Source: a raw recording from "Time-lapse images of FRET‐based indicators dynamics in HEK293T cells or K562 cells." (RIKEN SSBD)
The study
Clustered protocadherins are cell-surface adhesion proteins involved in neuronal self-recognition. Two separately transfected populations of live human HEK293T cells, one carrying a FRET donor and one an acceptor, were mixed and imaged 24 h later. The collection compares original with optimized linkers, and matched with mismatched protocadherin pairs.

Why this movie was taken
It is one recording of the matched chimera pair with optimized linkers. Both populations express mouse γB2 with EC2-EC3 from γA3, without the intracellular domain; one carries mTurquoise2 in EC1, the other Venus in EC5. Single-plane confocal, 60x, one donor-acceptor contact. Top, cyan: donor (405 nm excitation). Bottom, yellow: acceptor excited directly at 515 nm, not a FRET channel. Both panels show the same 27.6 x 7.2 µm field, 0.046 µm per pixel. 60 frames, about 1.03 s apart, 0 to 60.9 s. Between frames 10 (9.3 s) and 11 (10.4 s), a full-power 515 nm pulse was aimed at an undrawn 2.8 µm circle, about 43% from the left and 52% from the top of each panel. Lightly smoothed; fixed contrast per channel; no drift or fading correction.

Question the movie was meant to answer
Do donor and acceptor signals change in or outside the targeted circle after the pulse, and how do they behave over the following minute?

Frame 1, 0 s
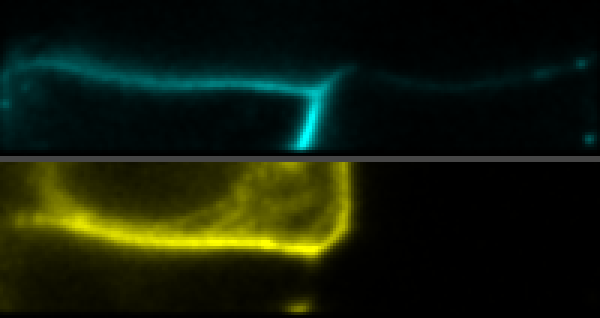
Two HEK293T cells press together and hold each other through protocadherins built to match. In clustered protocadherins generally, the EC1-EC4 domains of opposing molecules pair antiparallel, with EC2-EC3 setting much of the specificity (PMC5001838). Pairing should therefore bring mTurquoise2 in EC1 of one cell close to Venus in EC5 of its neighbour, allowing FRET to drain the donor's emission. Bleaching Venus in one patch tests this: donor freed from FRET should brighten there, and any later Venus return would suggest unbleached molecules moving in.

Before the pulse, donor and acceptor follow the same roughly 14 µm boundary, and the target lies on it. Venus is strong along this contact but also lines the acceptor cell's side wall and fills a reticular interior around a dark, probably nuclear, region. That interior pool is probably ER and secretory-pathway protein, so not all Venus is at the surface or paired.

The donor is moderate along the contact, already somewhat stronger toward the corner than toward the far end, much brighter on a short branch leaving the corner, and faint beyond. That branch is probably two apposed donor-cell membranes, with a Venus patch at its foot suggesting some acceptor protein there too. FRET quenching could contribute to the dimmer contact, but so could expression or membrane geometry, so steady brightness alone cannot show binding.

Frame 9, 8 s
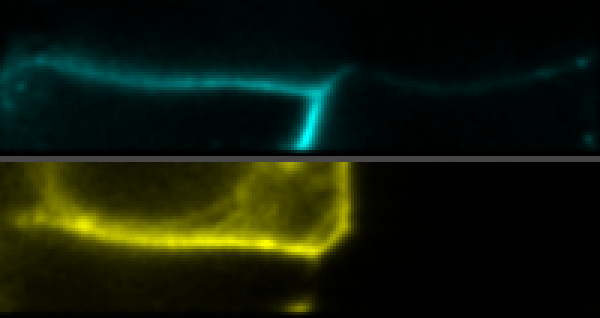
The contact holds steady before the pulse, while membranes inside the acceptor cell keep moving. Donor and Venus stay along the same boundary with no local gap or step in brightness. The corner and the bright donor branch also keep their positions, as expected of a settled adhesion.

Behind the contact, the Venus-filled network changes from one second to the next: strands blur and reform, and the dark space near the corner changes outline. This fits ER and transport membranes being remodelled, and supports the earlier guess that this pool is intracellular. Small donor puncta near the far end of the contact also shift, and are probably vesicles.

Venus, and to a lesser degree the donor, seem to dim slightly and broadly, most likely through bleaching by the imaging light. The baseline is therefore a slow decline, and a FRET response should stand out as a local donor rise against it. The steady contact itself does not yet show whether the molecules are paired.

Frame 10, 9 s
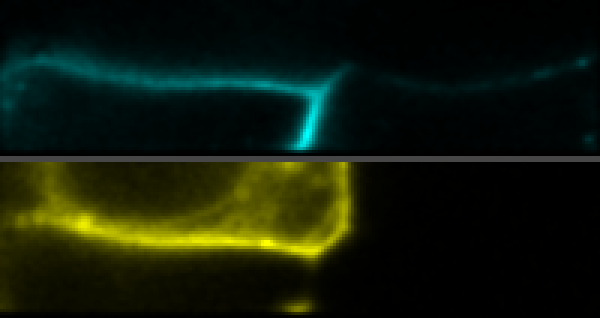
The adhesion stays unchanged in this last frame before the pulse, while the acceptor cell's internal membranes keep rearranging behind it. Donor and Venus hold their line and strength along the contact, and a small Venus-rich spot near the corner stays in place. That spot could be a local cluster of protocadherin or a fold of membrane; its persistence over a second does not tell these apart.

Inside the acceptor cell, strands between the nucleus-like dark region and the corner blur and re-form, and the dark space beside the corner becomes more clearly outlined, while one brighter node stays put. Shifting strands around a more stable node fit a remodelling ER network, though membranes moving through the focal plane could look similar.

The target region therefore enters the pulse with both fluorophores present and no donor rise of its own. Intracellular Venus lies close behind the contact, so a later Venus loss there may include molecules that are not at the adhesion.

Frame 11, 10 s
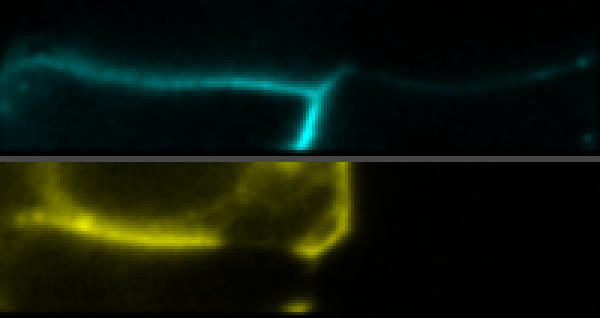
The pulse has destroyed Venus fluorescence along a stretch of the contact roughly 3.5 µm long, without breaking the adhesion: the donor-labelled membrane remains continuous across the gap. The small Venus-rich spot is gone too, while Venus persists on both flanks and at the corner, dimmer close to the target. The gap's fairly sharp ends suggest that little Venus protein moved along the contact in this first second.

In the same stretch, the donor is about 16% brighter than in the frames before, while the far-end flank and the bright donor branch change by only a few percent. That is what loss of a FRET acceptor should do, so some mTurquoise2 was probably within FRET range of Venus across the contact. Part of the gain could instead be photochemical: yellow-exciting light can brighten cyan proteins such as CFP and Cerulean by 10-15% without any acceptor (PMC3072413). Later frames must show whether it lasts.

Behind the contact, the acceptor cell's internal network has dimmed as well, to about a third just behind the gap and by roughly a fifth farther in. Spread of the bleaching light could explain this, as could rapid mixing of bleached protein through a connected ER; the Venus lost was therefore not all at the adhesion.

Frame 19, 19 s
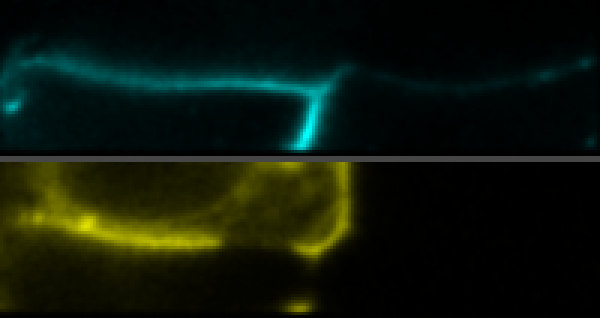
The protocadherins at the contact are barely exchanging, while the Venus pool behind them is mobile. Nine seconds after the pulse the Venus gap is still about 3.5 µm long and its ends remain sharp, whereas freely diffusing membrane proteins would typically have blurred it by now. The strip of acceptor-cell interior just behind the gap, in contrast, has brightened by about 40% since the pulse, although unbleached Venus elsewhere has faded. Unbleached protein is probably flowing back through a connected ER.

These constructs lack the intracellular domain, so the contact's immobility may come from extracellular binding. Clustered protocadherins can join through trans and cis contacts into zipper-like lattices (PMC8901172), and in HEK293 cells a γB4 lacking this domain forms ordered arrays between cells (PMC11830823). Crowding in the narrow cleft is another possibility.

The donor remains continuous along the bleached stretch. About half its initial gain over the far-end flank goes within a few seconds, leaving roughly 8%, so part of it was brief but not all. The lasting part is expected if mTurquoise2 still faces bleached partners.

In the donor cell, a donor-labelled punctum appears near the far end and moves roughly 0.8 µm in a second, consistent with a motor-driven vesicle.

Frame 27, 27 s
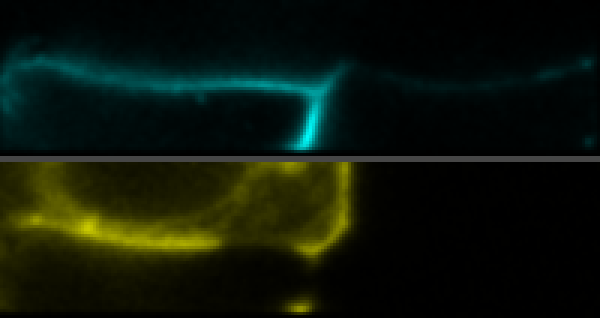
The contact protocadherins stay locked in place: 17 s after the pulse, the Venus gap keeps its length and abrupt ends, with no visible filling from either flank. A freely moving single-pass receptor in HEK293 membrane diffuses at about 0.2-0.4 µm²/s (PMC5579168) and would spread at least 2.5 µm in that time, enough to blur the gap. Behind it, the acceptor cell's interior has now nearly finished regaining Venus and stays well below its starting level. That ER-like pool therefore lies beside the bleached membrane without visibly delivering fresh protein to it.

The donor was already about 12% brighter in this stretch than on the adjoining far-end flank before the pulse, and is now about 22% brighter, so a true gain of roughly 8% persists. Both labels decline elsewhere, probably through imaging bleaching, which is why the gain has to be judged against the flank and its own baseline.

The donor cell's own traffic continues: the bright punctum travels away and leaves the field by about 23 s, and a faint one appears just beneath the contact at the end. Neither visibly merges with the contact.

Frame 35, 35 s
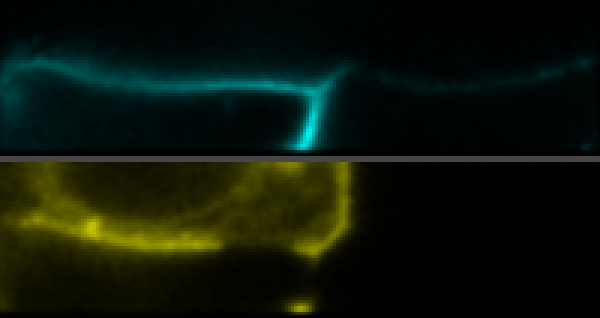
The adhesion still holds its bleached molecules in place 25 s after the pulse: the Venus gap keeps its length and its abrupt far-end edge. That edge is no wider than just after the pulse; if mixing has blurred it by less than about 0.5 µm, effective diffusion is probably below 0.01 µm²/s, at least tenfold slower than a typical free membrane protein. mTurquoise2 opposite the gap keeps its roughly 8% gain relative to the flank. This fits Venus not being replaced, but says nothing about whether donor molecules exchange, because newcomers would face the same dark Venus.

In the donor cell, the faint punctum travels about 1.3 µm beneath the contact toward the corner, averaging 0.16 µm/s with a pause, then dims in the last second as it sinks slightly away from the contact. It is probably a vesicle on the cytoskeleton. It shows no Venus partner, so nothing suggests that it carries protein pulled from the neighbour.

In the acceptor cell, strands near the nucleus-like region keep shifting, while the bright Venus spot on the far-end flank scarcely moves. A small Venus fleck appears along that flank late on, perhaps a vesicle, but does not refill the gap.

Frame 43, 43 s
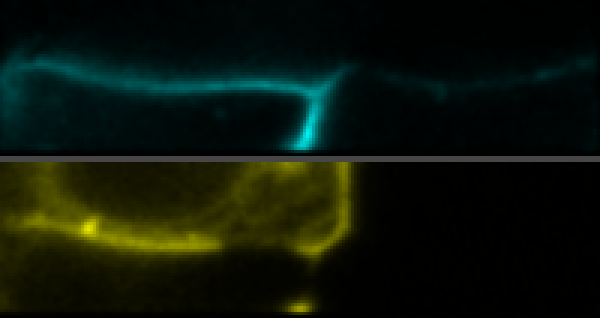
The contact protocadherins remain locked in place 33 s after the pulse. The Venus gap keeps its length of about 3.5 µm and its abrupt far-end edge, and mTurquoise2 opposite it keeps a gain of about 8% relative to the flank. The small Venus fleck stays about 1 µm short of the gap, and the bright Venus spot farther along hardly moves, so neither supplies it with fresh protein. The acceptor cell's interior behind the gap has levelled off after its partial return, holding steady while Venus elsewhere slowly fades.

Traffic continues on the donor side. A punctum appears on the faint donor membrane beyond the corner at 38 s, runs about 2 µm toward the adhesion by 42 s (roughly 0.5 µm/s), then stalls. Its directed run and abrupt stop fit a vesicle carried by motors just under the membrane. The vesicle that had crept along beneath the contact has drawn about 1 µm away from it and now mostly jitters in place, perhaps tethered.

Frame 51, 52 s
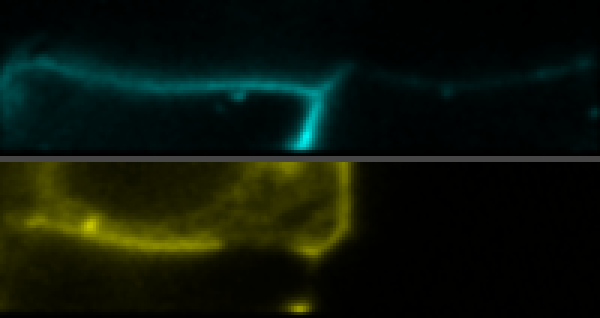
A vesicle in the donor cell now reaches the adhesion while the contact protocadherins stay fixed. A bright mTurquoise2 punctum comes into view near the corner at about 49 s, roughly 1 µm beneath the contact. It then runs about 1.8 µm in two seconds, first along the contact and then up to it, to lie against the bleached stretch by 52 s. So fast a run (roughly 0.9 µm/s) suggests motor transport, but nothing yet shows fusion. Its own fluorescence could add to the donor signal at that spot, so any local rise there should not be read as FRET. The fainter neighbouring punctum and the one beyond the corner nearly hold their places, consistent with tethering.

Some 42 s after the pulse, the Venus gap keeps its length and abrupt far-end edge, and mTurquoise2 opposite it had kept its gain of about 8% over the flank before the vesicle arrived. The small Venus fleck disappears early without refilling the gap. Near the acceptor cell's corner, strands draw apart around a clearer dark pocket, so its internal membranes are still remodelling.

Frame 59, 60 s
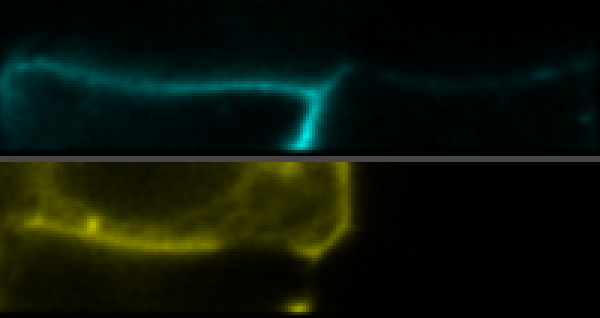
The vesicle that reached the bleached stretch leaves without visibly merging with it. By 53 s it has moved roughly 0.8 µm back into the donor cell and toward the contact's far end; it then passes its tethered neighbour, slows and fades by about 57 s. This looks like a brief visit on a cytoskeletal track rather than delivery. The neighbour and the punctum beyond the corner fade too, probably by leaving the focal plane. With the vesicle gone, mTurquoise2 along the bleached stretch keeps the same gain of about 8% over its pre-pulse relation to the flank, so the vesicle was not the source.

Fifty seconds after the pulse the Venus gap remains unfilled and its far-end edge abrupt, while the acceptor cell's ER-like strands close over much of the dark pocket. The molecules at the contact are therefore nearly immobile beside lively traffic in both cells and a mobile internal Venus pool. A bound lattice would do this, but so might crowding or cis assembly within one membrane. The local, lasting donor gain supports FRET across the contact, although mismatched pairs are needed to show how much of it depends on specific binding.

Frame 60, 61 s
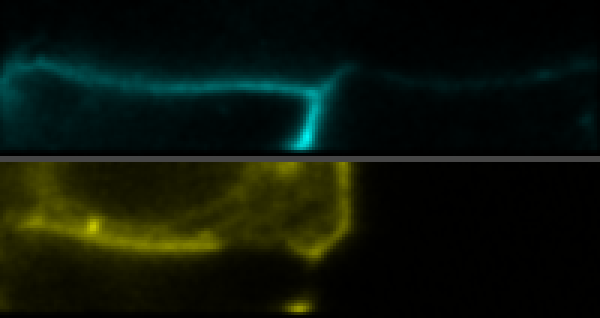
The adhesion ends the recording as the pulse left it, with its protocadherins still locked in place while the acceptor cell's internal membranes keep remodelling. Over this last second, ER-like strands running from the nucleus-like region toward the contact separate more clearly, and the dark pocket near the corner lengthens again. A small Venus bump now sits on the cytoplasmic side of the gap's far-end edge, perhaps an ER strand or vesicle brushing the membrane, but Venus does not advance into the gap.

The gap is still about 3.5 µm long 51 s after the pulse, and mTurquoise2 remains continuous across it. Exchange is therefore probably slower than a minute, though turnover over many minutes remains possible. The immobility should not be credited to matched trans binding: in one mismatched recording from the same collection (γB2γA3 donor, γB2 acceptor), Venus bleached along the donor-facing membrane also fails to return within a minute. Crowding, cis assembly or restricted movement of the construct in general could therefore explain it as well.

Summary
Two HEK293T cells adhere through protocadherins designed to match. In related clustered protocadherins, EC1-EC4 domains pair antiparallel across the contact (PMC5001838), which should bring mTurquoise2 in EC1 near Venus in EC5. From 0 to 9 s both labels follow the same roughly 14 µm boundary and fade slightly, probably through imaging bleaching. The pulse then removes Venus from about 3.5 µm of contact by 10 s, while the donor-labelled membrane stays continuous and becomes about 16% brighter there. Some donor was therefore probably within FRET range of Venus.

Over the next 51 s the gap keeps its length and abrupt far-end edge, and the donor settles, within a few seconds, to a lasting gain of about 8% relative to its flank. The contact protein is nearly immobile. The acceptor cell's interior pool is not: just behind the gap its Venus rises by more than half, mostly within about 15 s. Both cells stay active: ER-like strands remodel throughout, and a donor vesicle touches the bleached stretch at about 52 s, then leaves without visible fusion.

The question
Partly answered. Inside the target, Venus falls sharply and the donor rises between 9 and 10 s. Contact Venus does not recover by 61 s, whereas Venus just behind it partly does. The donor was already about 12% brighter here than on the far-end flank before the pulse; afterwards it is about 22% brighter. Outside, both labels mostly decline slowly without a comparable donor rise, although Venus also drops at the pulse in the interior and on the nearest flanks.

This supports FRET and slow exchange at the contact, but gives no reliable efficiency: the gain is small, fading is uncorrected and the target is undrawn. Direct brightening of the donor by yellow-exciting light, reported for CFP and Cerulean (PMC3072413), or a cyan-emitting Venus product could contribute. A weak donor-channel rise just behind the contact fits either a Venus product or out-of-focus contact membrane. A second matched recording shows a clear local rise (about 17%, then 13%). Two mismatched recordings show only about 3-4% in the target, with moving donor membranes making this uncertain. That favours a pairing-dependent part, but these are few contacts. Immobility is not specific to pairing, since bleached Venus in one mismatched recording does not return either.

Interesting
1. A compact Venus spot on the far-end flank sharpens after the pulse and creeps about 0.5 µm toward the gap, mostly by 35 s, ending on the contact's cytoplasmic side. It could be a forming endosome, or a vesicle or membrane fold; my confidence is low. Endosome markers, z-stacks and a dynamin inhibitor would test this.

2. The Venus patch at the foot of the bright donor branch brightens by roughly 20% while Venus on the acceptor cell's side wall loses over a third. A second donor-acceptor contact gathering protein is possible, but focus drift is equally plausible. A wider field, z-stacks and acceptor bleaching at the patch would help.

3. Venus behind the gap returns within seconds while the contact beside it does not. I am fairly sure of this contrast: the interior strip climbs from about 28% to 44% of its starting level as unbleached regions fade. Mobile ER protein mixing past fixed surface protein explains it best, though strands shifting into the strip could add. Why the surface protein is fixed stays open. Separate bleaches of ER, free surface and contact, with an ER marker and calcium chelation to loosen adhesion, would distinguish binding from crowding.

